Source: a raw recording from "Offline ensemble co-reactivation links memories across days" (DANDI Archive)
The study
The authors image dorsal CA1 of the mouse hippocampus through an implanted lens with a head-mounted one-photon Miniscope, alongside EEG and EMG. Mice explore a neutral chamber, receive weak or strong foot shocks in another chamber two days later, and are later tested in the shock, neutral and a novel chamber. The study asks whether reactivation of groups of neurons after learning links memories formed on different days.

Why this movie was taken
It belongs to the home-cage recordings made after sessions, here on the day of strong (1.5 mA) shocks; no stimulus is given. Adult male wild-type mouse Ca_EEG2-1; neurons express GCaMP6f (AAV1-Syn), brighter when calcium rises. Left: fluorescence, vessels dark. Right: dF/F against each pixel's 25th percentile in this clip, -2.2% (black) to +47.3% (white); active neurons are bright spots, but brain movement can also outline vessels. The clip runs 0 to 57.75 s, 173 frames, about 0.34 s apart, each averaging 10 raw frames, so fast events are blurred; pixels binned 2x2. No motion or bleaching correction; scale not recorded. Scored quiet wake 0 to 38.0 and 44.1 to 57.7 s, wake 38.1 to 44.0 s. It is an excerpt not chosen for its content and may be uneventful.

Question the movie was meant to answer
Which CA1 neurons, if any, are active in the home cage on the conditioning day, when, and does activity differ between scored states?

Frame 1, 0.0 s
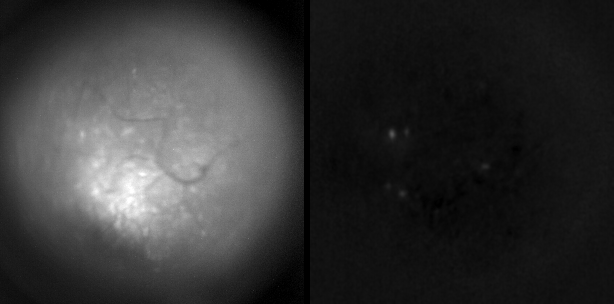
Dorsal CA1 is a thin sheet of excitatory pyramidal neurons, held in check by local interneurons so that few fire strongly at once. The synapsin promoter can drive GCaMP6f in both classes, but compact somatic flashes in this layer most likely come from pyramidal cells. When such a cell fires a burst, calcium enters through voltage-gated channels and GCaMP6f brightens within a fraction of a second, then fades more slowly as calcium is cleared. In other work, CA1 cells fire by place during exploration under theta rhythm, while in quiet wake groups fire together during brief sharp-wave ripples that can replay experience. This clip samples such offline activity on the strong-shock day; each frame averages too long to resolve ripples.

The mouse is in scored quiet wake, and CA1 is sparsely active: about five separate soma-sized spots exceed baseline in dF/F, two as a neighbouring pair with one the brightest, two more in the densely labelled region, and one fainter spot near the curved vessel. One frame cannot show whether their calcium is rising or decaying from earlier bursts. The bright patch of raw fluorescence is nearly absent from dF/F, so it probably reflects stronger expression or resting signal rather than current firing.

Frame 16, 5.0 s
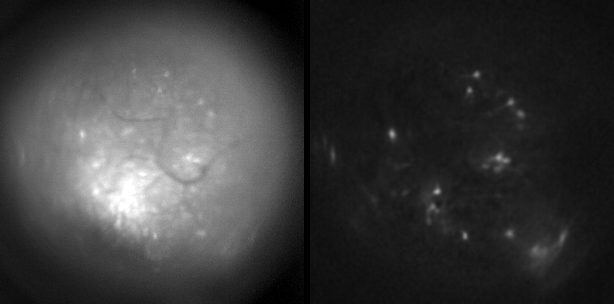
CA1 shifts from scattered single-cell firing to coordinated episodes while the mouse stays in quiet wake. The brighter cell of the starting pair was still loading calcium at first: it peaks at 0.3 s, fades almost to baseline by 4.0 s, then is bright again at 5.0 s, so it fired at least twice. At 2.0 s two widely separated cells flash, one beside the straighter vessel lighting its own process. Around 2.7 s a group lights up, mostly in the densely labelled region, and its brightest member dims over the next 1.3 s, as expected when calcium is cleared and GCaMP6f unbinds after a burst.

By 5.0 s a larger and mostly different set is active together, including a tight cluster within the vessel's curve and cells far across the field. The vessels hold position, so this is not brain movement; the streaked spots at the rim are probably cells distorted by the lens. Shared input from CA3, perhaps during sharp-wave ripples, could recruit such groups. In other CA1 endoscope recordings, however, trains of ripples raised calcium-event rates whereas single ripples did not [PMC6435325]. Without the EEG trace the cause is a guess, as is any link to the shock memory.

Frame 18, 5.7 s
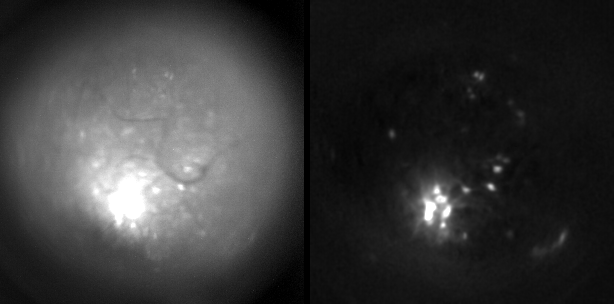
CA1 activity passes from the spread-out set to a compact group in the densely labelled region, which fires far more strongly. At 5.4 s its elongated patch, probably two or more touching somata, is already intense. By 5.7 s neighbours on the other side have caught up, and several cells saturate the dF/F scale. That stagger could be later recruitment or simply slower calcium build-up. Fine streaks radiating from the group are probably calcium-filled dendrites or axons, while the diffuse halo includes scattered light and out-of-focus neuropil.

Most cells active at 5.0 s dim together, as expected after a brief burst. Within the vessel's curve a different cell brightens as its companions fade, and another flashes just outside it, so recruitment is selective even among neighbours. Vessels stay put. Shared excitatory input or local disinhibition could drive the cluster; hyperexcitability from strong GCaMP6f expression is another possibility. The bright patch therefore holds cells that can fire strongly, not just high resting signal.

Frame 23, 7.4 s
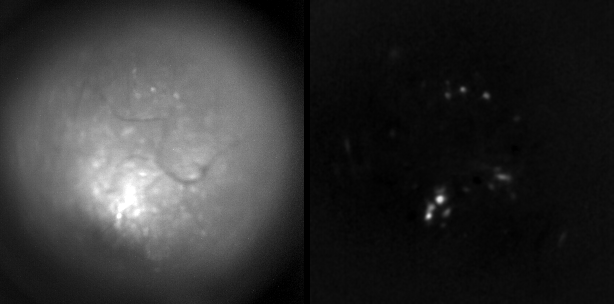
The densely labelled group in CA1 stops firing strongly and clears its calcium, while activity moves to other cells in continuing quiet wake. The group stays intense through 6.0 s, when its round upper cell has brightened further, then dims steadily to 7.4 s. The halo and radiating streaks are mostly gone by 6.7 s, ahead of the somata: thin processes probably clear calcium faster, and less somatic light is scattered. As the glare falls, the elongated patch separates into at least two bodies, supporting touching somata. The round cell has a darker centre in dF/F at 6.0 to 6.4 s. GCaMP6f excluded from the nucleus could cause this, but the same spot is brightest at rest, so a higher baseline or a camera ceiling is at least as likely. The decline argues against sustained seizure-like discharge, though not brief hyperexcitability.

Cells beyond the vessel's curve peak near 6.4 s. Beyond the straighter vessel, one cell flashes at 6.7 s and a neighbour peaks at 7.1 s; at 7.4 s an elongated spot brightens by the curve. These staggered onsets suggest successive small assemblies rather than one shared burst, but cannot establish replay order.

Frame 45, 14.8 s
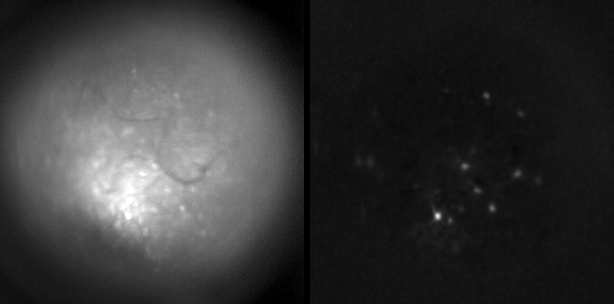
CA1 recruits three partly different groups in succession, with a lull between, all in scored quiet wake, so these swings need no change of scored state. By 8.7 s the densely labelled group has dimmed further and scattered cells around the curved vessel are active, amid fine streaks that are probably calcium-filled processes. At 9.7 s activity is stronger among cells within the curve and at the opposite rim; most fade by 11.1 s, and few remain at 12.4 s.

A new set follows at 13.4 s, led by intense cells just outside the curve and beyond the straighter vessel. Of the three cells active beyond that vessel at 7.4 s, one outer cell fires again and the middle one does not. Beside the third, a closely neighbouring cell fires instead. This suggests flexible recruitment rather than a fixed assembly, perhaps through changing CA3 input and local inhibition. By 14.8 s these cells are fading as a single cell in the densely labelled region becomes brightest. Reactivation of shock-related cells cannot be inferred without their earlier activity.

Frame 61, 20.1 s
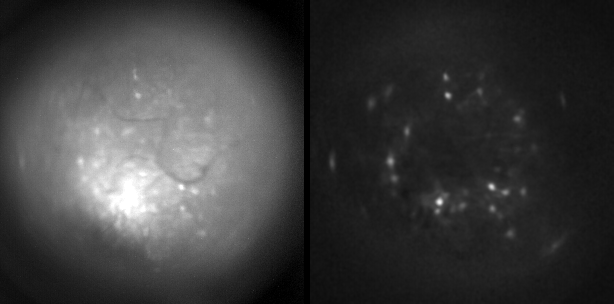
CA1 keeps passing activity between small, partly different groups, and by 20.1 s more cells are active across the field, still in quiet wake. As the 14.8 s cell fades, a tight cluster beside the curved vessel switches on within one frame at 15.4 s, then a stronger group, including probably touching somata, fires in the densely labelled region at 16.5 s. Activity thins at 17.5 s, but a cluster within the curve is active at 17.8 to 18.1 s and one rim cell peaks at 18.1 to 18.5 s, so the lull is brief.

At 19.1 s two cells just outside the curve flash intensely. The one farther from the vessel was fading at 14.8 s and had gone quiet, whereas its partner was not evidently active then, which supports flexible co-recruitment. Both dim by 20.1 s, while a cell in the densely labelled region stays bright as its surroundings brighten. Fluctuating shared excitation and local inhibition probably choose each set. The faint field-wide rise may be neuropil calcium, but illumination change could mimic it.

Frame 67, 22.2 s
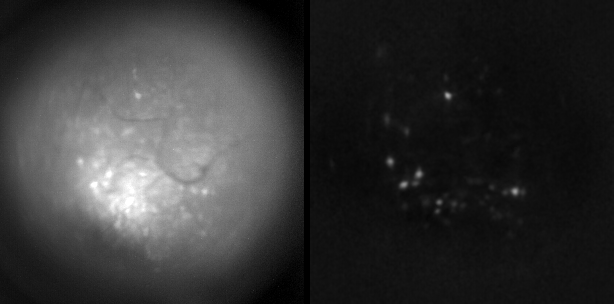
CA1 reaches a brief peak of shared activity at 20.5 s and then hands firing to new cells one or two at a time, still in quiet wake. At 20.5 s several cells in the densely labelled region, two at its outer margin and two beyond the curved vessel brighten together. A slight brain shift may exaggerate contrast in that frame, but these somata also brighten in the raw fluorescence.

Most then fade gradually, as calcium clearance predicts, while other cells start late. One beside the margin pair peaks at 21.2 s, a neighbour at 21.8 s, and a cell lying between the two fading cells beyond the curve also peaks at 21.8 s. That order skips back between already active cells, so a wave spreading through neighbouring tissue is unlikely; separate synaptic recruitment, with local inhibition limiting each set, is more probable. By 22.2 s these too are dimming, yet one cell beyond the straighter vessel flashes again after fading, which requires fresh firing rather than lingering calcium.

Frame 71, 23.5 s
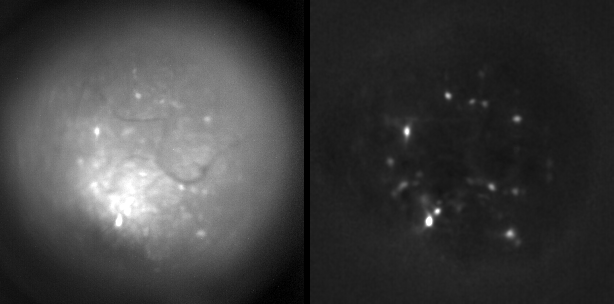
CA1 moves from one cell firing alone to another widely shared episode, still in quiet wake. The cell beyond the straighter vessel keeps loading calcium to a peak near 22.5 s, when a cell beside the curved vessel flashes briefly. By 22.8 s new cells have brightened within one frame at well-separated sites: a pair beyond the straighter vessel, one on the far side of the field, one well outside the curve, and two at the margin of the densely labelled region. Near-simultaneous onset over such distances favours shared input, perhaps from CA3, over local spread.

Their time courses then differ. The distant pair is already dimming by 23.5 s, while the larger margin cell and a cell on the opposite flank, only faintly lit at 22.2 s, stay intense, probably from longer bursts. A cell outside the curve brightens later as its elongated neighbour fades. The slight background rise at 23.5 s extends outside the labelled tissue, so an illumination or camera shift is more likely than neuropil calcium.

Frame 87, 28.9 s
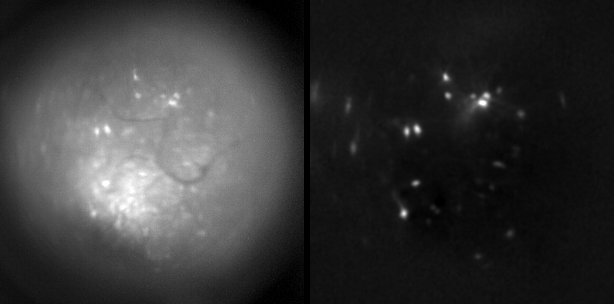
CA1 moves its strongest activity from the densely labelled region to a tight cluster beyond the straighter vessel, still in quiet wake. The margin cell stays intense until 24.2 s and then clears its calcium, while a cell just outside the curve stays bright at 24.5 to 25.2 s. At 26.2 s roughly ten cells in the densely labelled region light weakly together and mostly dim by 27.2 s, consistent with a few spikes each under shared input, though a small tissue shift could exaggerate such low contrast.

Firing then narrows to a few intense, widely separated cells at 27.2 s. One in the dense region had flashed at 24.5 s and faded, so it fires again; on the flank, the long-bright cell gains an active neighbour by 27.9 s. At 28.9 s the new cluster, only faint at 27.9 s, is intense, with a halo and streaks that are probably scattered light and calcium-filled processes. Strong local bursts are therefore not confined to the most heavily labelled tissue, which weakens overexpression as their sole explanation.

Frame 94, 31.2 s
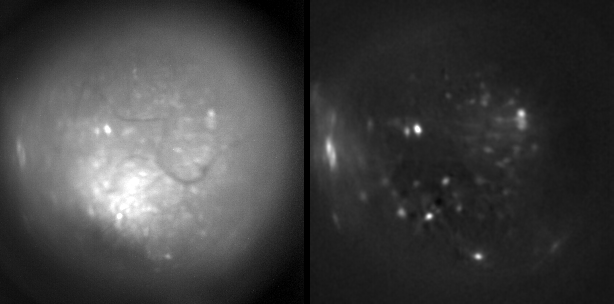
CA1 lets the cluster beyond the straighter vessel clear its calcium and recruits other cells in staggered turns, still in quiet wake. As that cluster dims, a cell at the outer edge of the densely labelled region flashes at 29.2 to 29.5 s, with an attached streak that is probably a calcium-filled process, and a second cell within the region brightens alongside it.

The flank pair shows that even adjacent cells fire separately. Both dim by 29.5 s, then one rebrightens at 29.9 s and its partner becomes the stronger at 30.6 s and stays intense while the first fades. This needs fresh spikes in each cell, so shared drive alone does not set their firing.

By 31.2 s elongated rim cells, a pair outside the curve and a dense-region cell are active together, again suggesting distributed input. These sites also brighten in raw fluorescence, but the diffuse haze and dark-edged speckle hint at slight tissue movement, so fainter spots are less certain.

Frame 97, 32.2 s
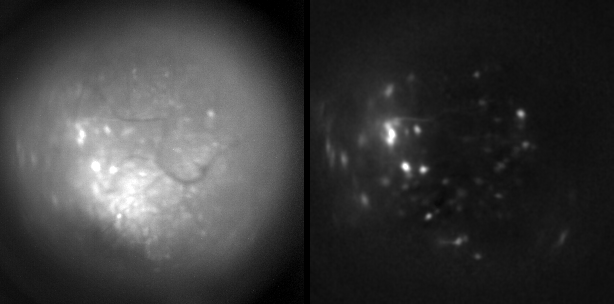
CA1 replaces the 31.2 s set with a strongly firing assembly on the upper flank of the densely labelled region, still in quiet wake. Two separate cells there and a patch near the end of the straighter vessel start faintly at 31.6 s and are intense by 31.9 s. This near-common onset suggests shared excitatory drive, possibly during ripples. The patch, probably several touching somata, brightens further at 32.2 s while the two cells level off, so burst lengths differ.

A fine process brightens with the patch and runs toward the straighter vessel; it is probably a calcium-filled dendrite or axon. The surrounding haze rises with the somata at 31.9 s and, allowing for a falling field-wide background, changes little by 32.2 s, so much of it is probably scattered somatic light.

The adjacent bright pair dims as these neighbours rise, which local inhibition could explain, but so could the end of its own burst. At the lower margin, one cell fades as its elongated neighbour brightens. The rim cell of 31.2 s fades over about a second, as expected when calcium is cleared after a burst.

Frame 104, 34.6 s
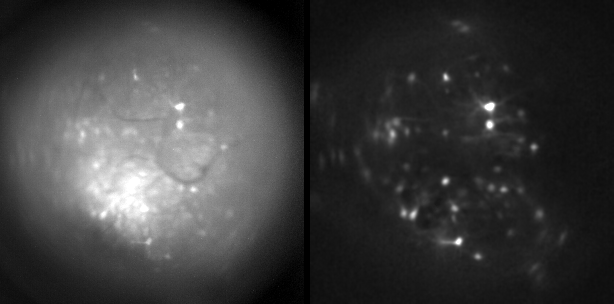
CA1 ends the flank assembly's burst and rebuilds activity as a scattered set, still in quiet wake, until more sites are bright at 34.6 s than in any earlier frame. The touching somata near the straighter vessel fire on to 32.6 s, still within their haze, then dim by 33.6 s. The haze drops sharply at 32.9 s, faster than the somata, so it probably combines scattered light with processes that clear calcium quickly.

New cells follow in turn: one at the lower margin at 32.9 s, one just outside the curve at 33.2 s, one in the dense region at 33.9 s. Past the inner end of the straighter vessel, the lower of two neighbours is moderately active by 33.6 s, but the upper overtakes it from 33.9 s. Only at 34.6 s does the lower saturate too, so it probably fired few spikes before a stronger burst. Shared drive with different thresholds or inhibition could explain this; spread between them is unproven. The elongated lower-margin cell, quiet at 33.6 s, fires again at 34.6 s, lighting its attached process.

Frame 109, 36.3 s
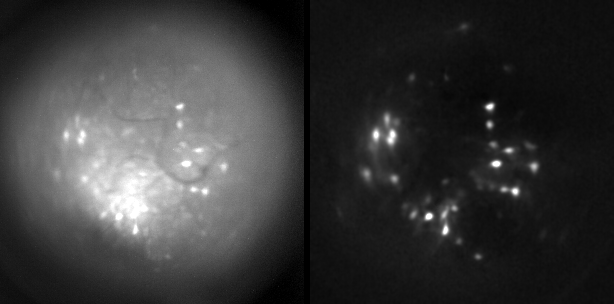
CA1 keeps participation near its widest so far while recruiting three partly different sets in quick succession, each before the last has cleared its calcium, all still in quiet wake. At 34.9 s a flank cell, a cell just outside the curve and several dense-region and lower-margin cells are bright together over long distances, again favouring shared input. The pair near the straighter vessel loses its halo and then dims, the lower cell faster, so the upper probably carried a larger calcium load or kept firing.

Two cells within the curve switch on at 35.6 s; one keeps rising to 35.9 s as its elongated neighbour levels off. By 36.3 s two dense-region cells are intense and new flank cells fire beside the earlier one, which now shows a second, touching soma. Just outside the curve, a neighbour overtakes the cell that fired first, again showing individual spiking within shared drive. The faint chain along the vessel could be edge movement rather than firing.

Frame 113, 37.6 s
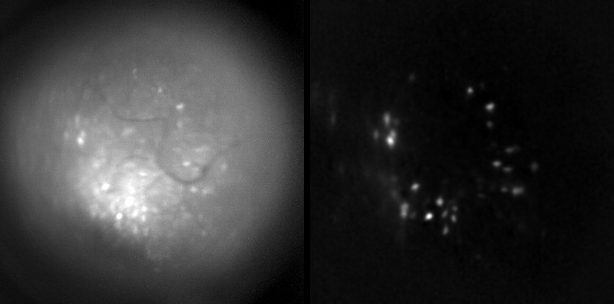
CA1 fires one more compact group in the densely labelled region, then lets most of the shared episode's calcium decay while a few new cells join, all in quiet wake just before the scored change to wake. At 36.6 s several closely packed dense-region cells are bright together amid haze. Two of them are newly strong and peak near 36.9 s, while the cell beside them stays intense throughout, probably from a longer burst. The cells around the curve and at the lower margin dim gradually, as clearance predicts.

Recruitment continues within this decline. On the flank, the lower of two touching somata brightens at 36.6 s and outlasts its partner. Inside the curve, a silent neighbour fires as the brightest cell fades, peaking near 36.9 s. At 37.3 s, one cell beyond the straighter vessel and another in the dense region flash. By 37.6 s, two adjoining cells at the dense region's outer edge fire and an upper flank cell rebrightens. These staggered onsets again suggest individual spiking, with input probably weakening overall.

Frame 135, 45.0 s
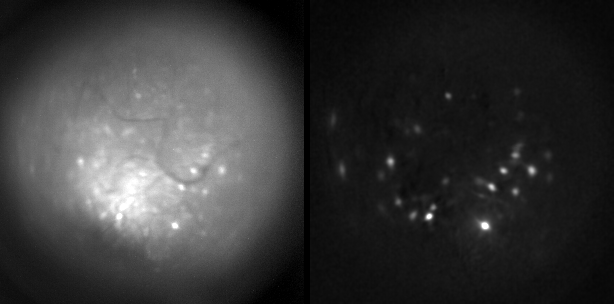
CA1 thins to sparse firing as the mouse enters scored wake, then recruits broadly again before that state ends, so waking does not simply switch this population up or down. By 38.9 s most of the earlier set has cleared its calcium, although elongated rim cells are active. At 40.0 s a cell beyond the straighter vessel, nearly faded, fires intensely with a neighbour.

From 41.3 to 42.0 s widely separated cells are active, roughly twice as many sites as at 40.0 s. One just outside the curve dims, then bursts again at 43.6 s, lighting the same streak both times, so the streak probably includes its own process. Also at 43.6 s, still in wake, a compact dense-region group fires amid haze. Clustered firing is therefore not limited to quiet wake; movement-related input or an awake ripple could drive it.

By 45.0 s, back in quiet wake, most of that group is fading and cells around the curve are active. One member, also the dense-region cell brightest at 37.6 s, remains intense. A lower-margin cell that first lit at 42.0 s and fires strongly from 42.6 s is now brightest, spanning the state boundary. One short wake bout cannot establish a state difference.

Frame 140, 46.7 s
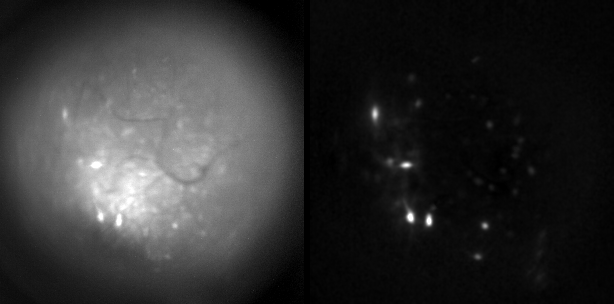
CA1 shifts its firing from the cells around the curved vessel to the outer edge and flank of the densely labelled region, in continuing quiet wake. The curve cells and the lower-margin cell fade gradually, as expected when spiking stops and calcium is cleared.

At the outer edge, a second soma switches on against the already bright one at 45.3 s. By 45.7 s they form one saturated patch, with fine radiating streaks at 46.0 s, probably processes plus scattered light. The bright centre ends up on the newcomer, so the first cell is probably already clearing its calcium. Beside them, a dim site rises sharply at 46.3 s and lights an attached process that is probably its dendrite.

An elongated flank cell and a more distant rim cell rise over the same 46.3 to 46.7 s. This favours shared input over local spread, while the flank cell's immediate neighbour dims, so recruitment remains selective. The blurred streaks at the opposite rim are probably out-of-focus cells or processes.

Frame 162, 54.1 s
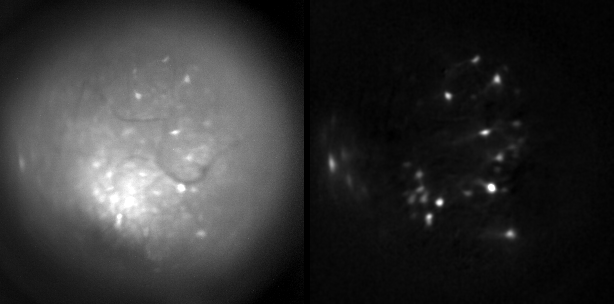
CA1 passes through a broad episode, a lull and a second broad episode, all in quiet wake, so population activity again swings widely without a scored state change. The outer-edge pair fades by 48.0 s as weaker cells light across the field. By 49.0 s a cell beyond the lower margin, the one that flashed at 29.2 and 32.9 s, has fired again, along with elongated rim cells; the margin cell that was bright at 45.0 s keeps fading. A cell just outside the curve and a group beyond the straighter vessel are active at 50.4 s.

Activity then contracts: at 52.7 s mainly a few dense-region and outer-edge cells stay bright. One outer-edge cell had nearly faded before refiring, and now a second, touching soma probably adds to its patch.

By 54.1 s widely separated cells are bright together, favouring shared input. Beyond the straighter vessel, one cell refires without most of its 50.4 s companions. Outside the curve, a neighbour fires beside the earlier, faded cell. Cell-specific excitation or inhibition probably picks members anew each time, although a fixed assembly firing incompletely remains possible.

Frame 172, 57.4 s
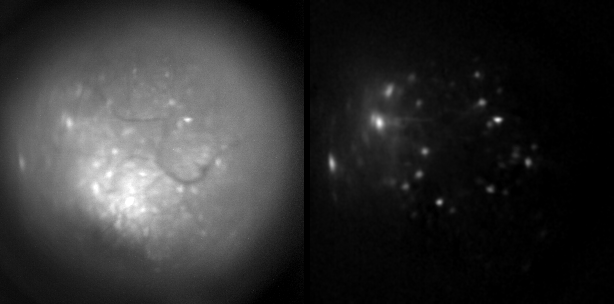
CA1 lets the broad 54.1 s episode decay while neighbouring cells fire in turn, then ends this interval with a strong burst on the upper flank, all in quiet wake. Beside the curved vessel, three closely spaced cells peak successively at 54.1, 55.1 and 56.7 s, each brightening as the previous one fades. Local inhibition or differently timed excitation could separate them; three turns cannot establish a replay sequence.

Just outside the curve, one cell dims as its neighbour peaks at 55.1 s, then rebrightens at 56.1 s with its attached process, so it fired again. A dense-region cell stays bright for most of the interval, probably from sustained or repeated spiking.

By 57.4 s two upper-flank sites, only faint at 56.7 s, are bright, the lower intensely so within a halo that is probably scattered light and neuropil. A distant rim cell is bright alongside them, which favours shared input. Strong clustered firing thus recurs on both sides of the brief wake bout, giving no clear state difference.

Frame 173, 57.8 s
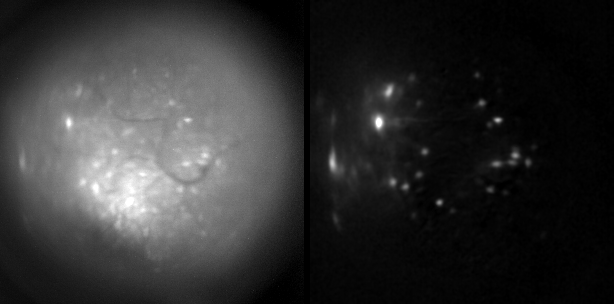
CA1 ends the clip still recruiting cells in quiet wake: the upper-flank burst strengthens as a separate group fires within the vessel's curve. The lower flank cell saturates as its upper neighbour brightens slightly, so calcium is still loading. The shoulder beside it at 57.4 s is lost within one frame, too fast for ordinary clearance, so it was probably tissue blur rather than a second soma.

Inside the curve, at least three cells brighten together in both dF/F and raw fluorescence, while a cell near the vessel dims. At the dense region's outer edge, a nearly silent cell switches on beside a steadily lit neighbour. Shared input reaching selected cells fits both, though the rim streaks and the line along the straighter vessel probably include movement.

Overall, the clip shows shifting, partly overlapping groups in both scored states. It cannot establish a state difference, ripple timing or links to shock memory.

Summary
Dorsal CA1 pyramidal neurons receive widely shared excitation, notably from CA3, while local interneurons limit how many fire strongly. Bursts admit calcium, which brightens GCaMP6f and then clears over seconds. At 0.0 s about five cells exceeded baseline. Distributed groups then recurred through quiet wake: a spread-out set at 5.0 s, a saturating dense-region group at 5.4 to 6.0 s, and shared episodes near 20.5, 22.8 and 31.2 s. Participation was widest at 33.6 to 36.6 s, before the scored wake bout, when the number of bright sites reached roughly twice the clip's average. Near-common onset at distant sites favours shared input over local spread. Neighbours nevertheless often fired in turn, so cell-specific excitation or inhibition probably shaped each group. Strong local clusters also appeared beyond the straighter vessel (28.9 s) and on the upper flank (31.9 and 57.8 s). Firing was sparse from 38.9 to 40.6 s as scored wake began, but within it a scattered set was active at 41.3 to 42.0 s and a dense-region group fired at 43.6 s. Broad quiet-wake activity followed at 45.0 and 54.1 s, with a lull at 52.7 s. Groups overlapped partly but shifted continually.

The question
The movie answers partly. It clearly shows that many putative pyramidal cells are active in the home cage, in staggered, partly overlapping groups: few at 0.0 s, most at 33.6 to 36.6 s, with several refiring. The state comparison stays unresolved. Bright sites average about 15 per frame in quiet wake and 13 in the single wake bout of about 6 s, and more than a quarter of equally long stretches of the clip are as low. Quiet wake holds both lulls (0.0, 12.4, 52.7 s) and strong clusters (5.7, 28.9, 57.8 s), while wake holds sparse firing (38.9 s) and a cluster (43.6 s). In other CA1 endoscope recordings, calcium events were more frequent during running than in quiet wake [PMC6435325], a contrast this short bout cannot test. Calcium can outlast spikes across state boundaries, touching cells may merge in such counts, and small tissue movements, below half a pixel at the vessels, still affect faint spots. Ripple timing and memory identity cannot be judged without EEG and session recordings.

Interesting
First, touching or adjacent cells alternate, as in the flank pair at 29.9 to 30.6 s and three cells beside the curved vessel at 54.1 to 56.7 s. Local inhibition or differently timed input could separate them. I am fairly sure of the alternation, unsure of its cause; motion-corrected source extraction with shuffled-time controls, then interneuron silencing, would test it.

Second, compact clusters brighten together at 5.7, 28.9, 36.6 and 43.6 s. They could reflect locally shared input, disinhibition, which promotes CA1 synchrony during awake immobility in other work [PMC11501041], or hyperexcitability from GCaMP6f expression. Slow, confined calcium waves have been reported in CA1 after synapsin-driven AAV indicators [PMC11265795], but these clusters rise within a frame or two and show no evident travelling front. The same mouse shows a dense-region cluster in a neutral chamber two days before the shocks, so they need not reflect shock. I am confident they occur, but scattered light may inflate the apparent synchrony. Two-photon imaging, EEG checks for epileptiform events and lower expression would separate these.

Third, some cells refire with different companions: one outside the curve fires at 13.4 s while its neighbour is silent, then with that neighbour at 19.1 s, and one beyond the straighter vessel fires at 50.4 and 54.1 s. This could mean flexible assemblies, or a fixed assembly firing incompletely. My confidence is moderate; longer registered recordings, assembly detection and ripple alignment would test it.

